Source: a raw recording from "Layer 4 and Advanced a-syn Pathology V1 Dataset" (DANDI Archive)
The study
Alpha-synuclein preformed fibrils, which seed Lewy-like aggregates, were injected into mouse primary visual cortex (V1), and neuronal calcium was imaged there in vivo, in layer 4 at 3-6 months and in another line at a later stage.

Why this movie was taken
It is one of many runs in the collection, not chosen for what it shows. It is a spontaneous activity run (session spont02) in live Scnn1a-Cre:GCaMP8s mouse 1389, 4 months after injection; the file does not say whether this mouse got fibrils or was a control. Two-photon imaging of GCaMP8s, targeted mainly to layer 4 excitatory neurons, which brightens when they fire; it does not label aggregates. Left: fluorescence, fixed contrast. Right: same field, dF/F above each pixel's 30th percentile in this clip, 0% (black) to +104% (white), so decreases are not shown; fine speckle is noise and embossed edges are tissue motion. The clip is raw frames 892-1491 of 3000 (10 Hz), 4 averaged per frame: 150 frames, 0 to 59.6 s, about 0.4 s apart, so brief events are blurred. Frames were rigidly aligned and smoothed; bleaching was not corrected. Scale not recorded; orientation may be rotated or mirrored.

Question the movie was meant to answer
What spontaneous calcium activity, if any, do the labelled V1 neurons show, and how is it distributed across cells and time?

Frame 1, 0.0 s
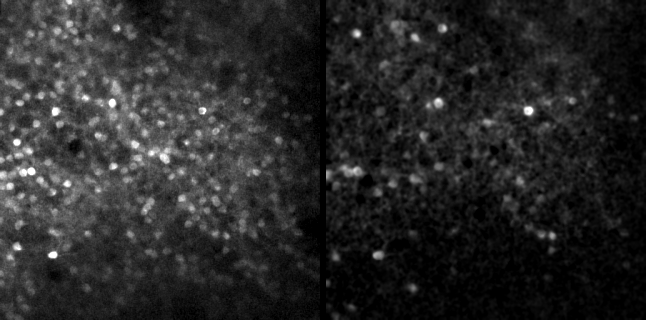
These are mostly layer 4 excitatory neurons of mouse V1, the main cortical target of visual thalamic input, which excite one another locally and pass activity on to layer 2/3. When such a cell fires, voltage-gated channels admit calcium; GCaMP8s binds it and brightens, then dims over hundreds of milliseconds as calcium is cleared, so near-single spikes may be missed here while bursts should show. With no stimulus described, firing should reflect thalamic drive, recurrent excitation and behavioural state, held in check by unlabelled inhibitory cells. Alpha-synuclein seeding could disturb that balance, but this mouse's treatment is unknown.

Packed small round somata are labelled, many with dim centres because the indicator is largely kept out of the nucleus. They thin out toward one side, probably where the imaging plane leaves the layer or expression falls, and the round unlabelled gaps are probably blood vessels.

The network is sparsely active at the start: perhaps two dozen somata stand above their own baseline, a few strongly, including one isolated cell in the centre of the labelled band and a small cluster at its densely labelled edge. The neuropil is also clearly raised, by roughly a tenth above its usual level, so axons and dendrites probably share weak activity, but most somata stay near baseline, so this is not a population-wide burst. Some bright somata show little dF/F, so resting brightness is not itself firing.

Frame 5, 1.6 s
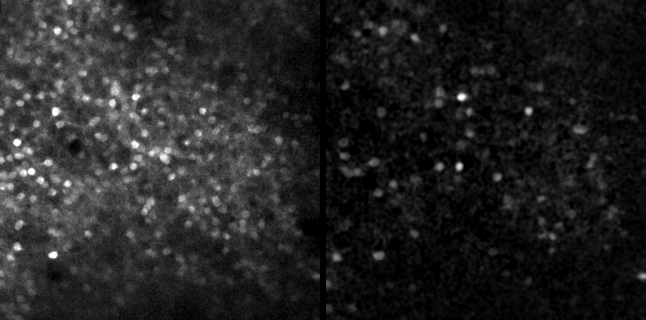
A small local group of neurons has fired nearly together. Between 0.0 and 0.4 s about six somata, near baseline or only weakly active before, rise in the middle of the labelled band, spread over several cell widths with quieter neighbours between them. Most peak around 0.8 s, and one soma near the densely labelled end rises over the same interval. They probably share thalamic or recurrent excitation, but 0.4 s sampling cannot show whether one led.

The cells then diverge. Most dim from about 1.2 s as calcium is cleared and firing falls, whereas the uppermost is undiminished at 1.6 s and the lowest is still strong, suggesting continued spiking rather than one brief burst. The isolated cell active at the start holds until about 1.2 s and then fades, and the small cluster at the densely labelled edge has also weakened.

Neuropil signal rises slightly at 0.4 s and then falls, consistent with a brief, weak increase in shared local activity, though out-of-focus cells could contribute. The active set has largely turned over without most of the population joining in.

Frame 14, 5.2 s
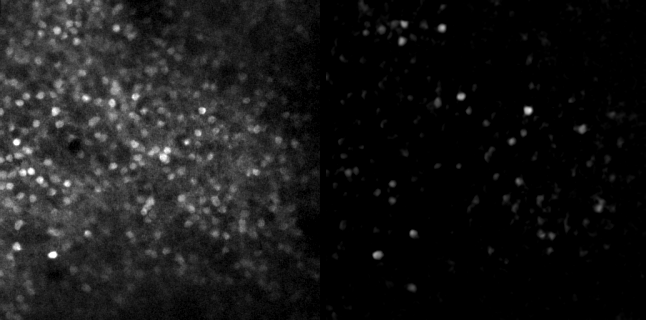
Activity passes to new scattered layer 4 neurons, at first one or two at a time, and then about ten become strongly active together around 4.0-4.8 s. The earlier group fades, except its uppermost member, which dims until about 2.8 s, regains strength by 3.6 s and stays raised to 5.2 s. GCaMP8s would have decayed well before then, so this cell probably keeps spiking.

On the sparsely labelled side, two neighbouring neurons build from 2.4 s, the stronger peaking near 3.2 s. From 4.0 s a cell closer to the edge peaks, the isolated mid-band cell that opened the movie re-fires to a peak at 4.8 s, and several others rise both on this side and near the densely labelled end. Their overlap suggests some shared drive, while unequal peaks show that each cell also follows its own mix of inputs. They do not establish a travelling wave.

Neuropil on the sparse side rises modestly around 3.2-4.0 s, probably from weak shared input. By 5.2 s it falls by about a tenth across the whole field, including poorly labelled tissue, without blurring. Focus change is therefore unlikely, although a brightness change could add to network quieting. Several somata still stand out.

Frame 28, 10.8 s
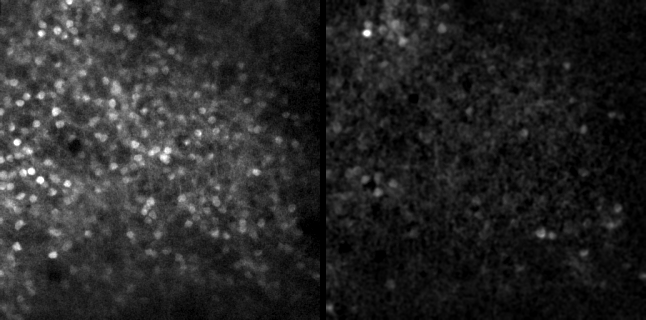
Layer 4 falls nearly silent and then resumes sparse firing that keeps changing hands, while a weak, diffuse signal comes and goes around it. From 5.6 to 6.8 s the neuropil is low and only a few somata are strongly active, as the isolated mid-band cell winds down.

Toward the sparsely labelled edge, a neuron only weakly raised at 5.2 s is strongly active by 7.2 s, dims, rebounds slightly at 8.8 s and is weak by 10.8 s. At the densely labelled end, a neuron bright by 7.2 s stays high to 10.8 s, so it is probably firing repeatedly. A touching neighbour builds from 7.6 s to a peak near 9.6 s and then dims. Elsewhere, one of two adjacent cells switches on to a peak at 9.2 s and fades as the other gains by 10.8 s, so even close neighbours do not simply follow one shared drive.

The neuropil signal rises at 8.4 s, falls by 9.2 s and returns at 10.8 s, strongest around the persistent cell. Weak shared input or an arousal change could cause this, and the tissue hardly moves during the rise. Several somata stay darker than their surroundings, so this is not a uniform population burst.

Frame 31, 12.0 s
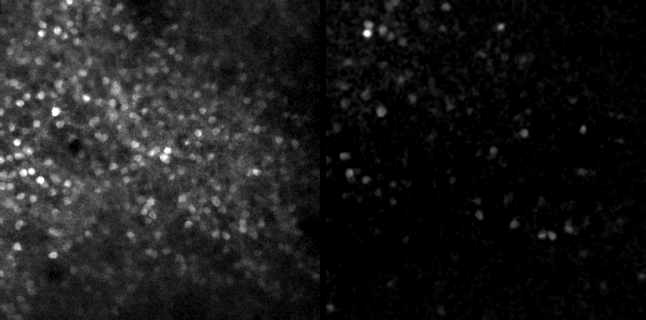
A brief, diffuse rise in activity accompanies the recruitment of a new, scattered set of layer 4 neurons. The neuropil signal grows further at 11.2 s, and a cell near the large round gap, probably a vessel, brightens as a ring with a short process, probably a dendrite carrying calcium signal too. It strengthens by 11.6 s and is still raised at 12.0 s. Two mid-band neurons and several toward the sparsely labelled side follow a similar course, so a weak shared input may have pushed only the most excitable or best-connected cells to spike.

The neuropil then falls by 11.6 s and is almost gone at 12.0 s, while these somata stay raised through continued spiking or slower calcium clearance. The fall is somewhat larger in labelled tissue than where few cells are labelled, and nothing moves or blurs, so much of it is probably axonal and dendritic calcium rather than focus change. In layer 2/3 of V1, neuropil signals fluctuate coherently over at least 200 micrometres and depend on brain state (PMC5519560).

The persistent cell at the densely labelled end keeps its signal, and its touching neighbour strengthens again by 12.0 s, suggesting partly shared, intermittent drive.

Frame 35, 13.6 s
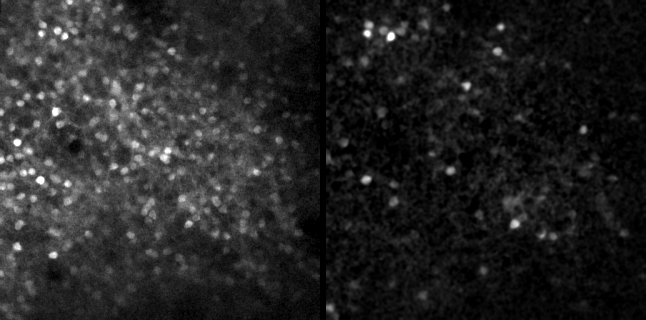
A second weak, diffuse rise peaks about 1.6 s after the first, and a different set of layer 4 neurons becomes active with it. Neuropil signal returns at 12.4 s near the densely labelled end and is widespread by 12.8 s. It dips at 13.2 s and rises again by 13.6 s, clearest in a patch around one strengthening neuron toward the sparse side. That patch suggests local dendritic and axonal activity within a wider shared fluctuation.

Near the persistent pair, which stays raised, another neuron switches on at 12.4 s and is very bright by 12.8 s. Two mid-band cells instead climb from 12.8 to 13.6 s. GCaMP8s rises much faster than this, so they are probably adding spikes rather than firing one burst. Meanwhile the cell near the vessel and two mid-band neurons from the previous set dim. Similar background rises thus accompany different active cells, consistent with selective inputs or recent firing history determining who spikes.

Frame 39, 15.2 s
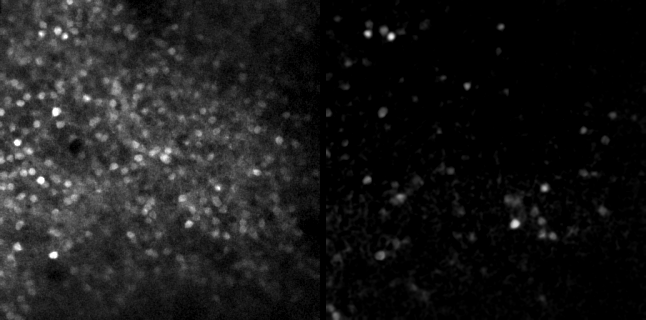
The diffuse activity subsides, while a few layer 4 neurons keep firing and others join, so somatic spiking does not simply track the background. The neuron toward the sparse side that was strengthening at 13.6 s stays bright to 15.2 s with its neuropil patch, and two adjoining neurons are clearly raised by 14.0 s. The cluster at the densely labelled end is high until 14.8 s and dims only modestly. Such plateaus outlast GCaMP8s decay, so these cells probably keep spiking, whereas several mid-band neurons fade gradually, consistent with slowing discharge.

By 15.2 s another soma has switched on near the persistent sparse-side cell, and one beside the smaller gap has built up since 14.8 s. The sparse-side gain against a falling background favours real, cell-specific firing. A soma near the large vessel gap appears to flare at 14.4-14.8 s, but its own signal stays nearly level once a small sideways tissue movement is allowed for.

That movement sharpens cell edges from 14.0 to 14.8 s. The background then falls in labelled and poorly labelled tissue alike, so quieter neuropil probably explains part of the change but brightness may contribute.

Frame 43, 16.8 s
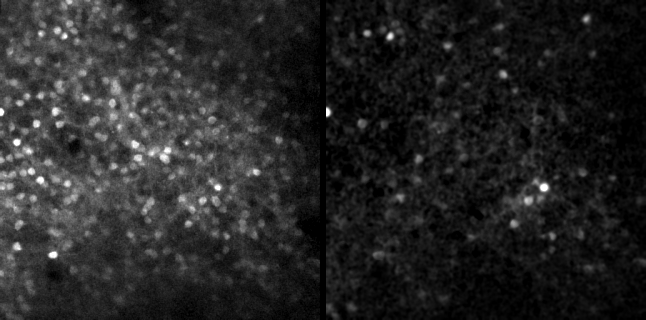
Firing passes between neighbouring layer 4 neurons in the sparse-side group. The long-active cell there dims steadily, while the neighbour raised by 15.2 s keeps climbing to become the strongest in the field at 16.8 s. Between them, one soma switches on at 16.0 s and has largely faded by 16.8 s, like a short burst, while another builds gradually, probably by adding spikes. Shared local excitation could keep the group active, but the different time courses imply cell-specific inputs or recent firing history.

Near the large vessel gap, a soma next to a fading one peaks at 16.0 s and then falls, while another cut by the field edge switches on and stays high. The pair at the densely labelled end remains raised.

Neuropil returns weakly in mid-band at 16.0 s. By 16.8 s the rise is field-wide and similar in poorly labelled tissue, with little tissue movement or blur. Weak shared input could produce it, though this alone cannot exclude a brightness change.

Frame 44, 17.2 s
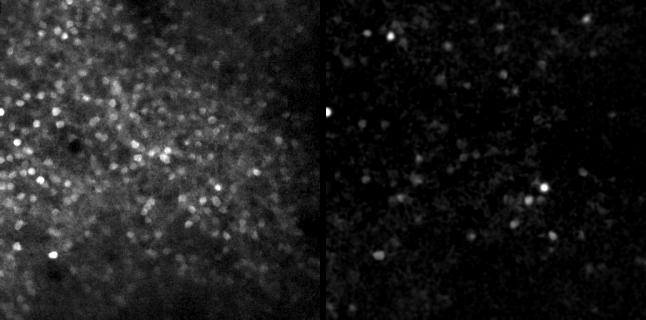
Layer 4 firing stays confined to a few cells, and the field-wide rise of 16.8 s collapses within 0.4 s without taking them along. The strongest sparse-side neuron holds its signal, and its close neighbour changes little against its surroundings, so both are probably still spiking. The soma just below them in the group weakens, as does a cell farther up the labelled band, consistent with calcium clearance after their firing slowed.

Two other somata gain against the falling background: one farther toward the sparse edge and one beside the smaller vessel-like gap. That makes new spikes more likely than a shared brightness change. At the densely labelled end, one member of the pair dims while the other stays bright, so their drive is again only partly shared.

The background falls by 8-10% in labelled tissue and by about 5% where few cells are labelled, with no shift of the tissue. The preceding rise was therefore probably in part a brief, weak wave of shared neuropil activity that recruited few somata, although a brightness change could add to it.

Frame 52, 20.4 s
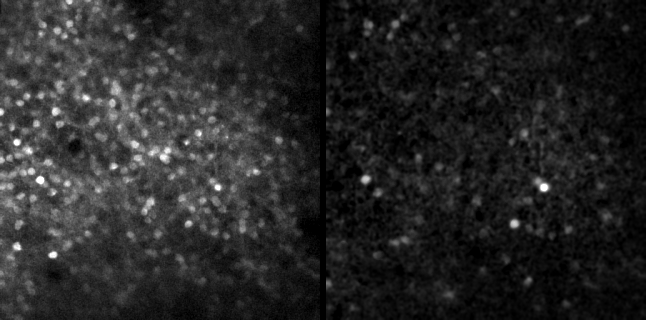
Layer 4 activity narrows to a few persistent neurons while others drop out. The strongest sparse-side neuron stays near the top of the dF/F scale throughout, more than 3 s, far beyond GCaMP8s decay, so it is probably spiking repeatedly. Its neighbour fades by 18.4 s, whereas the soma just below them, which had weakened at 17.2 s, builds from 18.0 s to a peak near 20.0 s, consistent with renewed firing. The group therefore continues through changing members rather than as a synchronous unit.

The brighter member of the pair at the densely labelled end dims by 17.6 s and keeps fading, and the cells at the field edge and beside the smaller gap decline more slowly. Below the large gap, another switches on by 19.2 s and stays raised. By 20.0 s a mid-band neuron joins, and a small spot touching the strongest cell strengthens by 20.4 s; it could be a soma or a dendrite.

A patch of neuropil brightens around the sparse-side group at 18.0 s, probably local axonal and dendritic activity. The wider background rises around 18.8-19.2 s, dips by 20.0 s and returns while the tissue stays still, so weak shared input is possible but no broad set of somata joins it.

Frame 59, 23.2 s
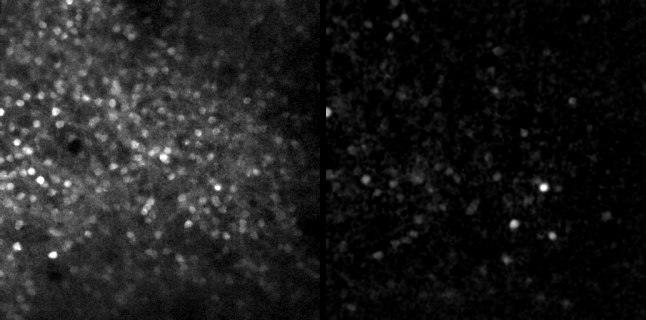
A small neighbourhood of layer 4 neurons fires together briefly, then quiets while separate sparse-side cells keep going. Near the large vessel-like gap, the cell already active at 20.4 s holds until about 22.0 s and then declines. A close neighbour climbs through 20.8 s to a peak at 21.2 s, stays high to 22.0 s and then falls away, and a third, weaker cell joins from 20.8 s. Two somata at the densely labelled end also brighten around 21.2-21.6 s, as the neuropil reaches its peak across the field. The coincidence suggests some shared thalamic or recurrent drive, with each cell also following its own inputs.

On the sparse side, the strongest neuron and the soma below it remain high to 23.2 s, so both are probably still spiking, while the small spot touching the former fades. Another group member is on by 22.4 s and stays raised, and a cell farther toward the edge peaks around 21.6 s and declines.

The neuropil then falls in steps, with a partial return at 22.4 s, to a low level by 23.2 s. The fall includes poorly labelled tissue but brings no shift or blur, so quieter shared input fits better than focus change; the sustained somata stand out against it.

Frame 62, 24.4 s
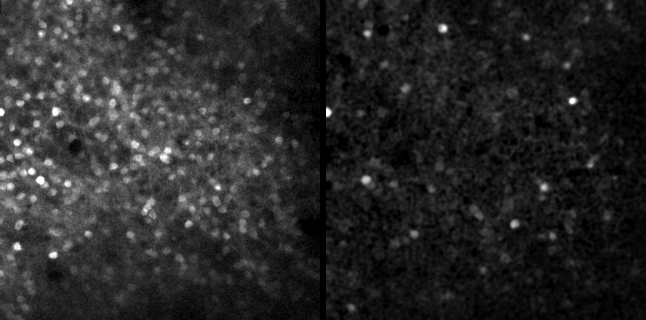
Layer 4 firing passes from a long-active neuron to several widely separated ones, again without recruiting the cells between them. The strongest sparse-side neuron, high for more than 7 s, begins to dim at 23.6 s and is moderate by 24.4 s, consistent with its discharge slowing and calcium being cleared. Its group member that joined at about 22.4 s also fades, while the soma below it declines only a little.

A different neuron toward the sparse edge, faint at 23.2 s, climbs to a strong signal by 24.0 s and keeps it, probably by adding spikes. A soma near the large vessel-like gap strengthens by 24.0 s, and one at the far margin of the labelled band starts then and is bright by 24.4 s. The long-active cell at the densely labelled end returns as well, and the field-edge cell stays high.

These gains begin while the background is low, so they reflect cell-specific firing. The diffuse rise at 24.4 s comes later, without tissue movement or blur. It extends into poorly labelled tissue, so out-of-focus axons and dendrites or a brightness change may contribute, but a weak shared input is a reasonable cause.

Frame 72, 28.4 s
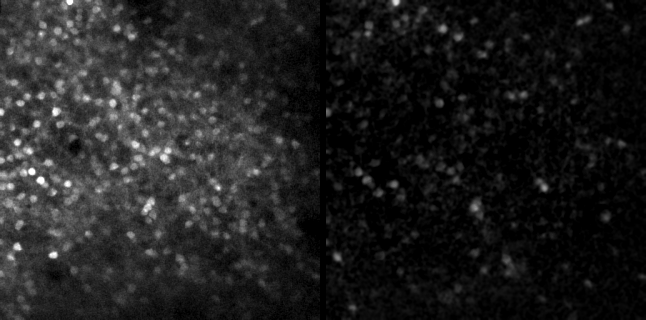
A local part of the layer 4 network now briefly activates together. Between 24.8 and 25.2 s roughly ten mid-band somata rise moderately within a patch of raised neuropil. At 25.6 s the patch still lingers around several of them while background falls elsewhere, and the tissue hardly moves, so focus change is an unlikely cause. Shared thalamic drive or recurrent excitation could bring these cells to a few spikes each. A broader, flatter neuropil rise follows at 26.4 s, again without blur; it may reflect more widespread weak input, though it also reaches poorly labelled tissue.

Meanwhile, the strong neuron near the sparse edge fades from 25.2 s, as another soma toward that edge peaks and then declines. Next to the bright cell at the labelled band's far margin, a neighbour switches on by 26.4 s and stays high to 27.6 s. At the densely labelled end, the long-active cell holds to 26.8 s and then weakens. Two adjacent sparse-side cells persist to 28.4 s, probably through repeated firing.

By 28.4 s the neuropil has fallen and most responses are modest, so activity has probably quietened.

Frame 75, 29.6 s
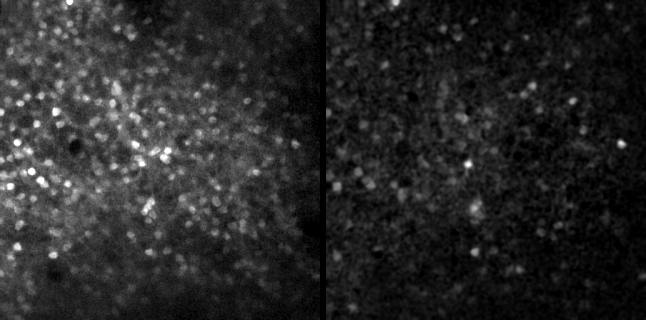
Layer 4 firing is handed on again, to a few separated neurons rather than the local patch that activated around 25 s. A mid-band soma near baseline until 28.8 s is very bright by 29.2 s and stays so at 29.6 s with a faint short process, probably a dendrite. This abrupt onset suggests a burst, with at least some firing probably continuing. Over the same interval, a neuron at the far sparse edge climbs from a weak signal to a strong one, while another nearer the band rises from 28.8 s and peaks around 29.2 s. Their rough coincidence across such distance could reflect common input, but may be chance.

The adjacent sparse-side pair fades by 29.2 s, consistent with calcium clearance once firing slows. A tight cluster of somata below mid-band peaks at 28.8 s and remains raised, and several cells in the densely labelled group dim as one nearby gains.

The background rises broadly from 28.8 s. Slight tissue movement sharpens its texture at first, but the rise continues to 29.6 s as that movement eases, so weak shared input probably contributes.

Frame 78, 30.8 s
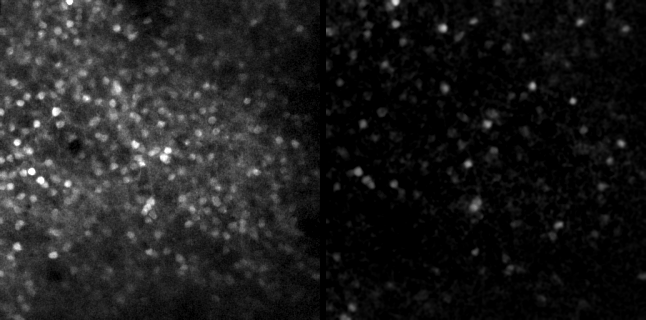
Layer 4 firing spreads to a larger but still scattered set of neurons while the previous leaders wind down. The very bright mid-band soma dims by 30.0 s and then holds a clear signal to 30.8 s, and the neuron at the far sparse edge also fades. Both courses fit slowing discharge rather than an abrupt stop.

Two other mid-band neurons, weak at 29.6 s, are strong by 30.4 s and hold to 30.8 s. Several somata along the far margin of the labelled band, including its sparse end, brighten by 30.4 s as well. Common input could explain this rough coincidence, but the silent cells between them argue against general recruitment.

In the densely labelled group, one soma briefly joins its persistent neighbour at 30.4 s and then drops out, again showing only partly shared drive. The tight cluster below mid-band changes little.

The background collapses at 30.8 s, by about 12% in the dense and middle parts of the band and somewhat less elsewhere, without shift or blur. Focus change is therefore unlikely; a sudden quieting of shared neuropil activity is probable, perhaps with some brightness change, while the active somata remain distinct.

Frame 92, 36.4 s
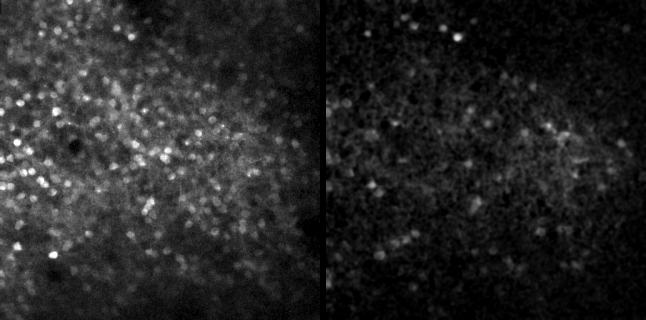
The neuropil falls quiet for about 4 s while a few separated layer 4 neurons fire strongly, so individual cells can sustain activity without much shared background. Most of the scattered set fades by 32.8 s. One densely labelled soma below the large gap rises sharply at 31.2-31.6 s and stays moderately raised, and the long-active cell at the densely labelled end builds again to the top of the scale by 33.2 s. Along the band's far margin, one neuron is strong at 32.8 s and its neighbour, already moderate, outshines it from 34.4 to 36.4 s, probably by adding spikes. Beside the smaller gap, one cell rises by 33.6 s and a short row of neighbours joins by 34.4 s, suggesting some shared local drive. A mid-band neuron builds from 33.6 s to a peak at 35.6 s and then fades.

At 36.4 s this quiet ends. Neuropil jumps across the labelled band, most on the sparse side, and about half as much in poorly labelled tissue. Thin processes, probably dendrites or axons, stand out there, and several nearby somata begin to rise in the same frame. Synaptic or arousal-related input fits, because the tissue barely moves and does not blur, although a local focal contribution is not excluded.

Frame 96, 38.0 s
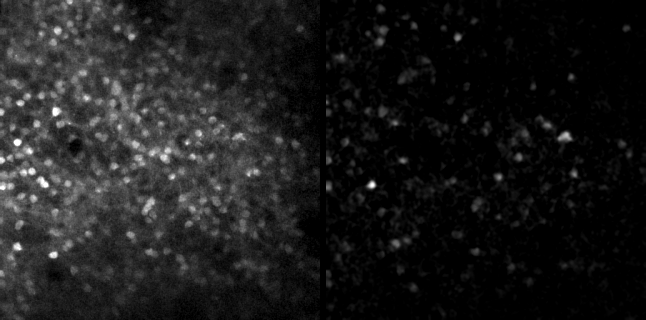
A local group of layer 4 neurons now fires strongly on the sparse side, where the neuropil and thin processes had brightened. Several of these somata were already rising at 36.4 s. At 36.8 s a tight clump of what look like two or three touching somata becomes strong, with a faint process below it that is probably a dendrite, and separate somata nearby strengthen with it. Another soma between them follows, building to a peak at 37.6 s. Neuropil and somata thus rose within the same 0.4 s sample, so shared synaptic input is likely, but the movie cannot show that neuropil led.

The recruitment reaches beyond this group: a few mid-band and densely labelled somata also rise at 36.8-37.2 s and then weaken, so part of the drive is probably shared more widely. The clump stays strong to 38.0 s, probably through continued spiking, while its separate partners dim. The long-active cell below the large gap strengthens and holds, and the leading far-margin neuron winds down.

Neuropil subsides from 37.6 s and collapses by 38.0 s. Slight tissue movement at 37.2-37.6 s sharpens the texture, but the active somata persist against the falling background.

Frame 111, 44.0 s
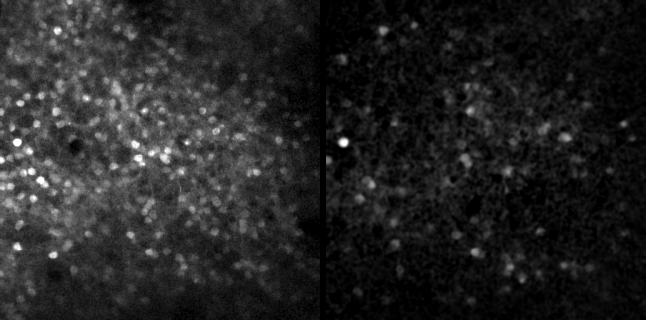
A single layer 4 neuron now dominates through sustained firing while the sparse-side group winds down. At the densely labelled end, this soma has little dF/F at 38.0 s, switches on at 38.4 s, nears the top of the scale by 38.8 s and stays there to 44.0 s. More than 5 s far outlasts GCaMP8s decay, so it probably spikes repeatedly, although the saturated display hides changes in rate. It was already bright at rest, so such bright cells can still respond strongly.

The sparse-side clump stays strong, with a second peak near 40.8 s, then dims but remains raised. The long-active densely labelled cell fades by 40.8 s; a soma there and a neighbour regain moderate signal by 43.2 s. A touching mid-band pair, weak at 40.8 s, becomes raised between 41.2 and 42.0 s, suggesting shared drive.

At 44.0 s, another mid-band soma strengthens within diffuse neuropil signal, and one nearby shows a thin process below it, probably a dendrite. The tissue is nearly still then, so weak shared or local input is more likely than focus change.

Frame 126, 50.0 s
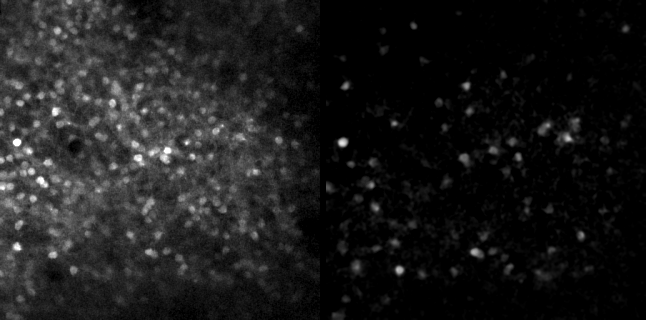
Layer 4 neurons activate together across several parts of the field, while the dominant cell at the densely labelled end stays near the top of the scale for most of the time to 50.0 s. More than 11 s of raised calcium strongly suggests repeated spiking. At 44.8-45.2 s about thirty somata are raised, some fifteen of them strongly, on the sparse side within a patch of raised neuropil, among densely labelled cells and below mid-band. This is still a small minority, but the overlap favours shared thalamic or recurrent drive.

On the sparse side, most of these cells dim by 46.4-46.8 s and several rise again at 47.2-47.6 s, with a second neuropil rise. Those recurring partners suggest common input. By 50.0 s the set has largely changed: one soma and the earlier clump return, but two of the strongest cells at 44.8 s do not.

Elsewhere, one mid-band neuron becomes strong by 46.0 s and holds to 48.8 s, while the cell just below it fades, returns by 47.2 s and weakens again. Two cells below mid-band stay raised together to 48.8 s, and a cell at the densely labelled end flares at 48.8-49.2 s. Overlapping drive thus still leaves each cell its own time course.

The near-black background at 50.0 s includes poorly labelled tissue but brings no blur, so widespread neuropil quieting is likely, with brightness change not excluded.

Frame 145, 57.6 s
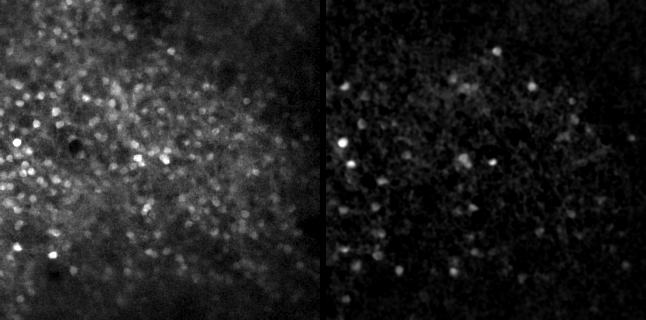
Layer 4 activity thins out and then rebuilds in separate cells, with the densely labelled end staying active throughout. The sparse-side group largely fades by 52.4 s, leaving few strong somata across the rest of the field through 53.6 s. The dominant neuron is still strong at 57.6 s, about 19 s after it rose, probably through repeated firing; impaired calcium clearance is a less likely alternative. It dips to roughly half between 50.4 and 51.6 s and recovers by 52.0-52.4 s. The neuropil is lowest at that time too, so a pause in shared input or a brightness change may add to slower spiking. A neighbour is on by 53.2 s, weakens, and is strong again at 57.2-57.6 s, and another cell at that end fires separately around 52.8-54.0 s, so neither simply follows the dominant cell.

Between 54.8 and 56.0 s activity rebuilds: a mid-band neuron nears the top of the scale at 55.2 s and holds to 56.4 s, and several somata below mid-band and in the densely labelled group switch on. A touching mid-band pair raised at 50.0 s returns by 57.6 s. A cell at the band's margin stays raised to 57.6 s, when another nearby has switched on.

At 57.6 s neuropil rises in a patch in the upper mid-band, suggesting local input. Small tissue movements continue from about 52.8 s, so fine edges in this stretch are less reliable than the bright somata.

